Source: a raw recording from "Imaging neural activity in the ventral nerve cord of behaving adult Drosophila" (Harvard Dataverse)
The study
The authors open the dorsal thorax of adult flies to image nerve cord neurons by two-photon microscopy while the tethered animal moves its legs on an air-supported ball.

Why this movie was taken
It is one whole trial of many, collected to assess what Moonwalker Ascending Neurons encode during behaviour. Adult female, MAN > GCaMP6s, tdTomato. Left: x-z cross-section of the neck connective; cyan is GCaMP6s (calcium), red is tdTomato (activity-independent), white is both. A dorsal and a ventral axon pair are labelled, but spots are not individually identified and may include other axons; left/right is unrecorded. 0.104 µm/px horizontally; depth scale unknown. Each frame averages 2 scans, smoothed, fixed contrast per channel, without added motion correction, so shifts or changes shared by both colours suggest tissue motion. Right: infrared side view, one snapshot per frame; yellow is a computed tint marking movement; black where video is missing (it covers 0.8-245.4 s). Steps and walking direction are not resolved. 300 frames, 0.821 s apart, 0-245.4 s. Air puffs: 9.2, 10.4, 13.1, 24.3, 45.1, 53.7, 61.1, 68.6, 95.9, 99.0, 127.6, 140.4, 150.7, 187.6, 190.7, 222.5 s. No control group.

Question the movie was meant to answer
Does calcium change in any of the labelled axons, and if so, in which, and how does its timing relate to the fly's movements and the puffs?

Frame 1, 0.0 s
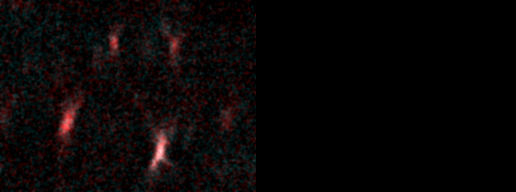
Moonwalker ascending neurons have cell bodies in the ventral nerve cord and send axons through the neck connective to the brain, so this cross-section samples traffic travelling headward. In earlier work, activating moonwalker ascending neurons helped suppress forward walking and so favoured backward walking, which makes them candidates for telling the brain about a change in locomotor state. When such an axon fires, calcium enters through voltage-gated channels and GCaMP6s brightens, then fades over a second or more, so individual spikes are not resolved. tdTomato reports only how much axon lies in the plane. The experiment asks whether calcium rises with spontaneous movement, with puffs, or with neither.

At the start, four main axon profiles are cut across: a closely spaced, weaker pair, probably the dorsal one, and a wider-set, brighter pair, probably ventral. Fainter lateral signal may come from other axons. tdTomato dominates most profiles, which fits low calcium. The deepest of the ventral profiles looks closer to white, so it holds relatively more GCaMP6s signal; a single frame cannot separate higher calcium from higher sensor expression. The first puff is still 9 s away and the behaviour video has not begun, so I can't say whether the fly is moving.

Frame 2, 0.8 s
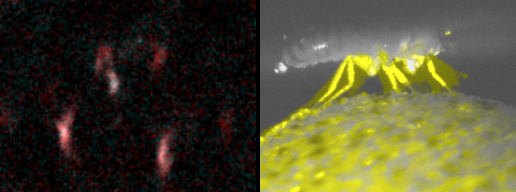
The fly is already active without a puff: in the first available video the movement tint marks its legs and the ball beneath them, more than 8 s before the first stimulus. The neck connective has moved too. The dorsal and ventral axon profiles lie deeper than before and have changed shape in both channels, which fits the connective being displaced, perhaps by leg and body muscle, perhaps by an internal pump such as gut or heart; the fly's state a frame earlier is unknown, so leg movement cannot be singled out.

A new profile just below one dorsal axon carries both GCaMP6s and tdTomato. Because the activity-independent marker appears with it, it is probably axon brought into the plane, or the same axon caught twice as it moved during the averaged scans, rather than a silent axon switching on. The shallower ventral axon has gained GCaMP6s relative to tdTomato and now looks closer to white along its core. That could be a calcium rise accompanying spontaneous movement, but one frame during tissue motion is weak evidence.

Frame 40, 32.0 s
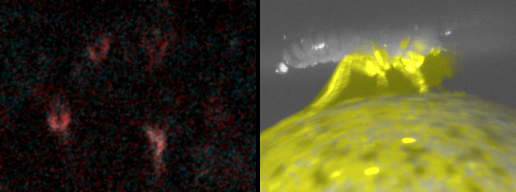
The ventral axons go through clear calcium rises in this interval, while the dorsal pair shows none. The deeper ventral axon fires first and alone: GCaMP6s outshines tdTomato by 2.5 s, peaks near 3.3 s and has partly cleared by 6.6 s, all before any puff. Activity can therefore be one-sided and needs no stimulus. It rises again at 9.0 s, in the frame that also contains the first puff, so which came first is unresolved. Its partner follows at 10.7-11.5 s, when both axons are raised together. Their bent, doubled outlines reflect tissue motion, but movement alone would not shift the balance between the two markers. By 16.4 s both are back near baseline, as expected once firing stops and calcium is cleared.

The puffs may have recruited the second axon, but spontaneous activity could also explain it. After the 24.3 s puff no labelled axon rises in any of the following frames. The legs move throughout, including now with calcium low, so leg movement alone is not sufficient. Against these rises, the change I noted at 0.8 s looks too small to count.

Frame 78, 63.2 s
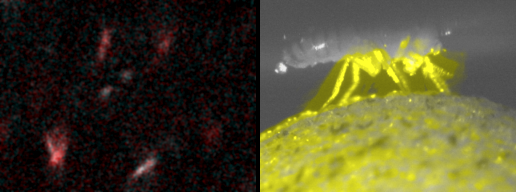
The dorsal axons now join in, rising and falling together three times. The first rise begins at 32.8 s and peaks at 33.7 s, as the fly gathers its legs and comes to a stop, more than 8 s after the last puff; it clears while the fly stands. The second accompanies a brief spontaneous burst of movement at 38.6-40.2 s. Neither needed a puff. The third and strongest starts at 46.0 s, 0.9 s after a puff and about one frame after the legs begin to move; GCaMP6s far outshines tdTomato through 48.4 s, then fades as the fly stands still, nearing baseline by 52.5 s. Tissue motion alone would not shift that balance.

The ventral axons are one-sided again. The deeper one whitens with the first dorsal rise at 34.5 s; the shallower one rises with the third and fades more slowly, still raised at 51.7 s, while its partner stays tdTomato-dominated.

Movement alone does not drive the dorsal pair: from 54.2 s, just after another puff, the fly moves hard for about 5 s with no dorsal rise. The shallower ventral axon rises again more modestly at 56.6-59.1 s, through distorted outlines. The dorsal pair may report one kind of action rather than movement in general.

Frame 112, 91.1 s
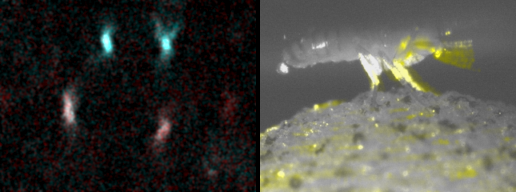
The dorsal axons fire together again, this time without a puff: the last came at 68.6 s. They stay tdTomato-dominated through vigorous movement after that puff (69-75 s) and through rest. Movement resumes at 82.1 s, and one frame later GCaMP6s dominates both dorsal axons, with the legs arched and the knees raised. The signal peaks at 83.7 s, dips by 86.2 s and surges again to a peak near 88-89 s, so there were at least two bursts of firing. By 91.1 s, as the ball slows and a forelimb moves ahead of the head, it is already declining but still high.

A puff is therefore unnecessary, and movement onset is followed promptly here but not at 69 s. In other flies, moonwalker ascending neurons were most active when the fly pushed the ball or walked backward, and less so in forward walking [PMC10076225]; a particular leg action of that kind could explain the selectivity, though one snapshot cannot identify it. The shared timing suggests common input or coupling.

The deeper ventral axon fires without the dorsal pair at 64.0-65.7 s, across the end of a movement. Both ventral axons also rise during the dorsal bursts, the shallower near 85 s and the deeper near 87-88 s, so the pairs are not locked together.

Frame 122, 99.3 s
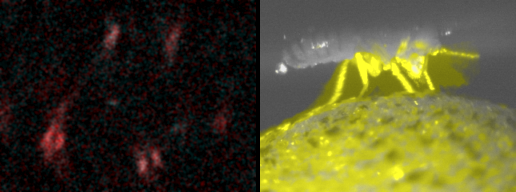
The dorsal axons appear to stop firing near the start of this interval, and their calcium clears in parallel: GCaMP6s dominance weakens through 92.7 and 93.6 s, and by 95.2 s both axons are near baseline. The forelegs keep moving ahead of the head while the other legs stay planted and the ball is still. This could be head grooming, but one view cannot confirm it. Since calcium falls during this action, foreleg movement alone does not sustain dorsal firing, and the high signal at 91.1 s may partly have been left over from the preceding leg sweep.

The puff at 95.9 s is followed by vigorous leg and ball movement at 96.8 s, yet both pairs stay tdTomato-dominated through 97.7 s. A puff plus movement onset is therefore not sufficient, which further weakens the start-signal idea. At 99.3 s the fly moves vigorously again, but only 0.3 s after another puff, too early to rule out a response. The small midline profile carries both markers and shifts depth, so it is probably a displaced axon.

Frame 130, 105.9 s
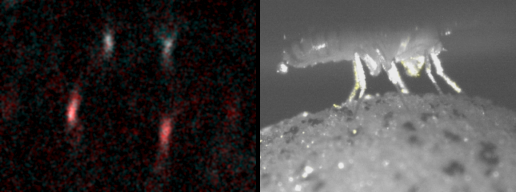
The dorsal axons fire together again, while the ventral pair shows no comparable rise. Both dorsal axons are still tdTomato-dominated at 100.1 s, although the legs and ball are already moving hard. They begin to whiten at 100.9 s, as the legs arch with raised knees, and by 101.8 s, 2.8 s after the puff, GCaMP6s dominates in both; it is strongest around 101.8-102.6 s. The rise therefore follows movement that is already under way and probably needs a particular action or recruited input beyond it. A delayed puff effect remains possible, but the 95.9 s puff produced no dorsal rise even 3.4 s later.

By 105.1 s the fly stands almost still and dorsal calcium is falling; at 105.9 s both axons are nearly white, still slightly raised. That fits firing ending near the stop, with residual calcium clearing during rest.

The ventral axons bend and double but stay tdTomato-dominated, so tissue motion does not explain the dorsal change. The extra profile below one dorsal axon at 102.6 s has much less GCaMP6s relative to tdTomato, so it is probably a separate, displaced axon rather than a double image.

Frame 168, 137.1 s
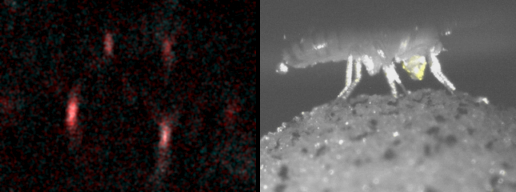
The dorsal axons fire together again, and the deeper ventral axon runs through its own, longer episode. No puff came between 99.0 and 127.6 s, so neither needs one. The ventral axon leads: it whitens from 110.0-110.8 s as the fly moves hard, while dorsal calcium is still low. The dorsal pair starts at 112.5 s, GCaMP6s dominates both by 113.3 s and they peak near 116 s. At 116.5 s each appears twice with the same offset, so tissue motion probably doubled them.

As the fly stops, the two diverge. By 121.5 s it stands still and dorsal calcium is nearly cleared, but the deeper ventral axon had climbed further, peaking at 119.9-120.7 s, and is still strongly raised. It has largely cleared by 124.8 s in the same stance, with a weak residue. That suggests a second burst of firing late in the movement, at the stop or into rest, without its partner. Ventral calcium may report something beyond leg motion, such as an internal state.

After the 127.6 s puff, vigorous movement through 134 s brings only weak whitening in the dorsal pair and both ventral axons. By 137.1 s the fly rests and all four axons are near baseline.

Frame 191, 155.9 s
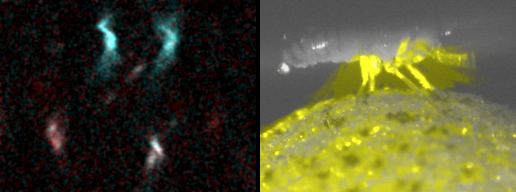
The dorsal pair and the deeper ventral axon fire in turn here, with the ventral rise coming second, unlike the previous episode, in which it began first. At 140.3 s, about when the puff arrives, the fly starts to move and all four axons are tdTomato-dominated. One frame later the dorsal axons whiten, and by 142.0 s GCaMP6s dominates both. At 146.1 s, as movement slows, they fade while the deeper ventral axon rises. By 149.4 s the fly stands still, the dorsal pair is near baseline, and that ventral axon is strongly raised without its partner. As around 120 s, its strongest signal spans a stop, although the rise began while the legs still moved.

The ventral axon stays high through the next puff and brief, interrupted movement, still strong at 154.3 s. A plateau of about 8 s points to continued firing, because its previous peak cleared within about 4 s. The dorsal axons remain low at 152.7 s, start at 153.5 s with all the legs arched and the ball turning more slowly than a frame before, and peak at 154.3-155.2 s; they are still high at 155.9 s, when the ventral signal is declining. The arched stance at both dorsal onsets may be part of the relevant action.

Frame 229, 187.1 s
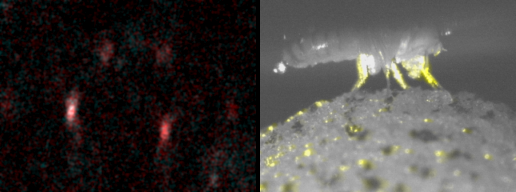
The dorsal axons fire together three more times within one long movement bout, with no puff since 150.7 s. Their calcium dips at 160.1 s and surges to a peak at 162.6 s, clears towards 168.3 s, peaks again at 170.8-172.4 s, dips at 176.5 s and peaks a last time at 178.2-179.0 s, although the legs move almost without pause. Firing therefore marks particular episodes within the bout, not movement itself. The rises tend to begin when the legs are gathered and the ball turns more slowly, as in the snapshots at 160.9, 169.9 and 178.1 s.

The deeper ventral axon rises with the dorsal pair near 171 and 178-179 s, without its partner, while the fly is moving vigorously. By 182.2 s the fly stands still and that axon is tdTomato-dominated, so my link to stopping or rest weakens for it.

The shallower ventral axon instead fires after this stop. It rises from 182.2 s, outshines tdTomato at 183.9 s, its strongest signal so far, and fades by 187.1 s, while the fly stands and the other three axons clear. Its earlier whitening, near 158-161 and 175-177 s, was weaker. This rest episode without a puff shows it has independent activity.

By 187.1 s, just before the next puff, the fly is almost still and calcium is low again, with a slight residue in that axon.

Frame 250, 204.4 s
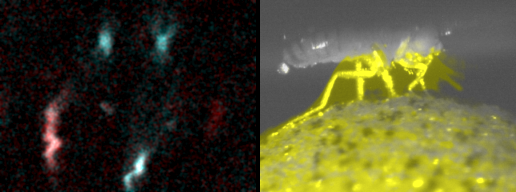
The dorsal axons fire together again several seconds into renewed movement, and the deeper ventral axon joins them without its partner. The 187.6 s puff brings only a brief movement and leaves all four axons tdTomato-dominated 2.8 s later. After the 190.7 s puff the legs and ball move hard at 192.9 and 195.3 s, yet calcium stays low. The puff may start movement, but neither it nor this movement onset is enough to drive these axons promptly.

The ball nearly stops at 196.2-197.0 s while a foreleg moves ahead of the head. The dorsal rise starts as full leg movement resumes at 197.8 s, and by 198.6 s GCaMP6s dominates both dorsal axons while both ventral axons remain low. The deeper ventral axon follows from 201.1 s and peaks near 203.6 s; at 204.4 s all three remain high. The dorsal signal has lasted about 6 s with more than one peak, which suggests continued or repeated firing. The ventral rise comes with the fly still moving, which further weakens my stop-or-rest idea. The ventral axon may instead receive slower or later input within a bout. The shallower ventral axon whitens only slightly through heavy tissue motion.

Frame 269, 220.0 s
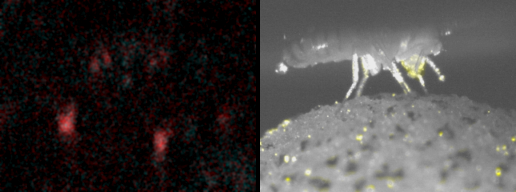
The dorsal axons stop firing while the fly is still moving hard, and the deeper ventral axon clears after them. GCaMP6s in the dorsal pair has weakened at 206.8 s, is close to baseline by 209.3 s and is tdTomato-dominated by 211.7 s, although the legs and ball keep moving vigorously through 215.0 s. Dorsal firing therefore ends within the bout, so it probably marks an episode of it rather than ongoing locomotion.

The deeper ventral axon stays strongly raised at 206.8 s and through 209.3 s, then fades to mostly cleared by 211.7 s. It does not rise again as the fly slows at 217.5 s or stands at 220.0 s with only slight foreleg movement, further evidence against a consistent stop signal.

The shallower ventral axon rises between 210.2 and 211.0 s and stays moderately raised until about 215.0 s, when the dorsal pair is low, then returns to baseline. Several successive frames through changing outlines make this separate activity more likely than a motion artefact, although GCaMP6s never clearly outshines tdTomato. No puff came during this interval.

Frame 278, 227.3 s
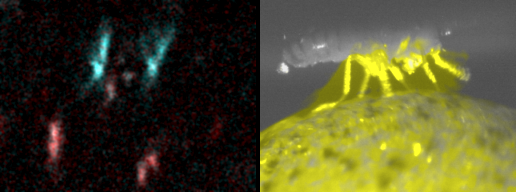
The dorsal axons fire together again, but only after the fly has been moving hard for a few seconds. At 221.6 s it stands with slight foreleg movement and all four axons are low. Vigorous movement begins by 222.4 s, too close to the 222.5 s puff to say which came first. Both dorsal axons remain tdTomato-dominated at 223.2 and 224.9 s while the legs and ball move strongly, so movement onset again fails to drive them promptly. By 226.5 s, 4 s after the puff, GCaMP6s far outshines tdTomato in both, and it stays high at 227.3 s.

This delay resembles the 190.7 s trial and suggests input recruited later in a bout, perhaps by a particular action; a slow puff effect remains possible. The neighbouring small profile at 227.3 s carries both markers without GCaMP6s dominance, so the rise is specific to the dorsal pair.

The deeper ventral axon whitens slightly at 224.9 s, and both ventral axons are modestly whiter at 226.5 s despite doubled outlines. No strong ventral episode has followed yet.

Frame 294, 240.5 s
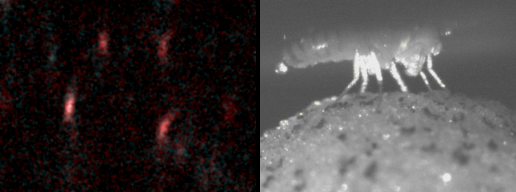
The dorsal axons stop firing early in this interval while the fly keeps moving hard, and their calcium clears in parallel. GCaMP6s still dominates both, but more weakly, at 229.8 s; they are nearly white at 231.4 s and close to baseline by 233.9 s, although the legs and ball move vigorously through 236.4 s. Clearing over several seconds fits firing that ended soon after 227.3 s, with slow sensor decay. As in the previous long bout, dorsal firing occupies only a few seconds of the movement, so it probably reports a particular action or transient input rather than ongoing locomotion.

The deeper ventral axon whitens only modestly at 233.9 s and is tdTomato-dominated again by 238.0 s. A strong deeper ventral rise therefore need not follow a dorsal episode, which suggests at least partly separate input. As the fly comes to a stop at 238.9 s the shallower ventral axon whitens modestly and fades within about 2 s, a weaker version of its activity after the stop at 182 s. By 240.5 s the fly stands with all four axons low.

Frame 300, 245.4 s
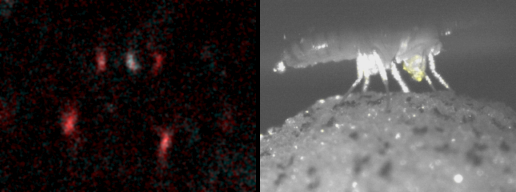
All four axons stay quiet while the fly stands with its legs planted and moves mainly the underside of its head, perhaps the proboscis. The movement tint is concentrated there at 242.1, 242.9 and 245.4 s, yet tdTomato dominates both pairs throughout, so this action does not visibly recruit them.

The connective keeps moving although the legs are still. The dorsal axons sink at 241.3-242.1 s and again at 244.6-245.4 s, about 4 s apart, and the ventral axons are stretched and deepest about a frame later, at 242.9 s. Earlier rests repeat the cycle, including frames when the head is still, so neither legs nor head movement is needed. An internal pump such as gut or heart could drive it, and a faster rhythm sampled once per frame could look this slow.

The midline profile at 241.3, 242.1 and 245.4 s is relatively rich in GCaMP6s. It comes and goes with these shifts and carries tdTomato too, so it is probably a displaced axon, though a calcium change in it cannot be excluded.

Across the trial, the dorsal axons fire together in discrete episodes during vigorous movement, whereas the deeper ventral axon follows a partly separate schedule. Neither puffs nor movement onset reliably drive them.

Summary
Moonwalker ascending neurons carry nerve cord signals headward through the neck connective. When they fire, calcium entry raises GCaMP6s against the steadier tdTomato reference, and the signal clears over seconds. The dorsal axons worked as a pair, with almost identical time courses (correlation 0.97), in about thirteen episodes, near 34, 40, 47, 83-89 (two peaks), 102, 116, 142, 154, 163, 172, 179, 199-205 and 227 s. Each began while the legs moved, but much vigorous movement passed with the pair quiet, and in long bouts it fell silent while the legs kept moving (about 207-215 and 230-236 s). The ventral axons were more independent. The deeper one rose without its partner at about 3, 65, 111-122, 146-154, 171 and 201-209 s. The shallower one rose with it at 11 s and without it at 47-52 s and, with the fly standing, at 183-186 s. Longer rest left all four low. The axons bent, shifted and doubled in both channels, so only changes in marker balance counted as calcium.

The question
Partly answered. Calcium clearly changes in all four main axons, most strongly and synchronously in the dorsal pair. Dorsal episodes start within about a second of movement onset in some bouts (39, 46, 83 and 141 s), 3-6 s later in others (113, 198 and 226 s), and not at all in several (54, 69 and 96 s). Puffs are neither necessary (34, 83, 113 and 171 s) nor sufficient: five of sixteen were followed by a dorsal rise within 4 s, about what shifting the puff times would give by chance (4.5). In two other flies recorded without puffs the dorsal pair also rose together repeatedly. Deeper ventral activity may precede, overlap or outlast dorsal episodes, or occur alone. Sparse snapshots and unresolved steps leave the encoded action, walking direction and causality open.

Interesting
Dorsal rises tend to begin when the legs are gathered or arched and the moving ball is less motion-blurred than during fast running. In a later survey these neurons were most active during pushing of the ball and backward walking [PMC10076225], and pushing would fit here. The blur link is modest but exceeds time-shifted controls; the action itself is my guess. Fast leg and ball tracking, aligned to dorsal onsets, would test it.

The two ventral axons act one-sidedly: the deeper one was strongest across stops at about 120 and 148 s, the shallower one in the rest after 182 s. This could reflect lateralised input, perhaps concerning turning, or an internal state. One-sidedness is secure; the order relative to the dorsal pair and the link to stopping are not consistent. Tracking turns while imaging identified left and right axons would test it.

While the fly stands, the connective still cycles in depth about every 4 s as sampled, the dorsal axons roughly one frame ahead of the ventral ones. Head or leg movement is not needed, so gut or heart pumping is likelier, possibly a faster rhythm aliased by slow sampling. Fast tdTomato imaging with the heart and gut in view would tell.

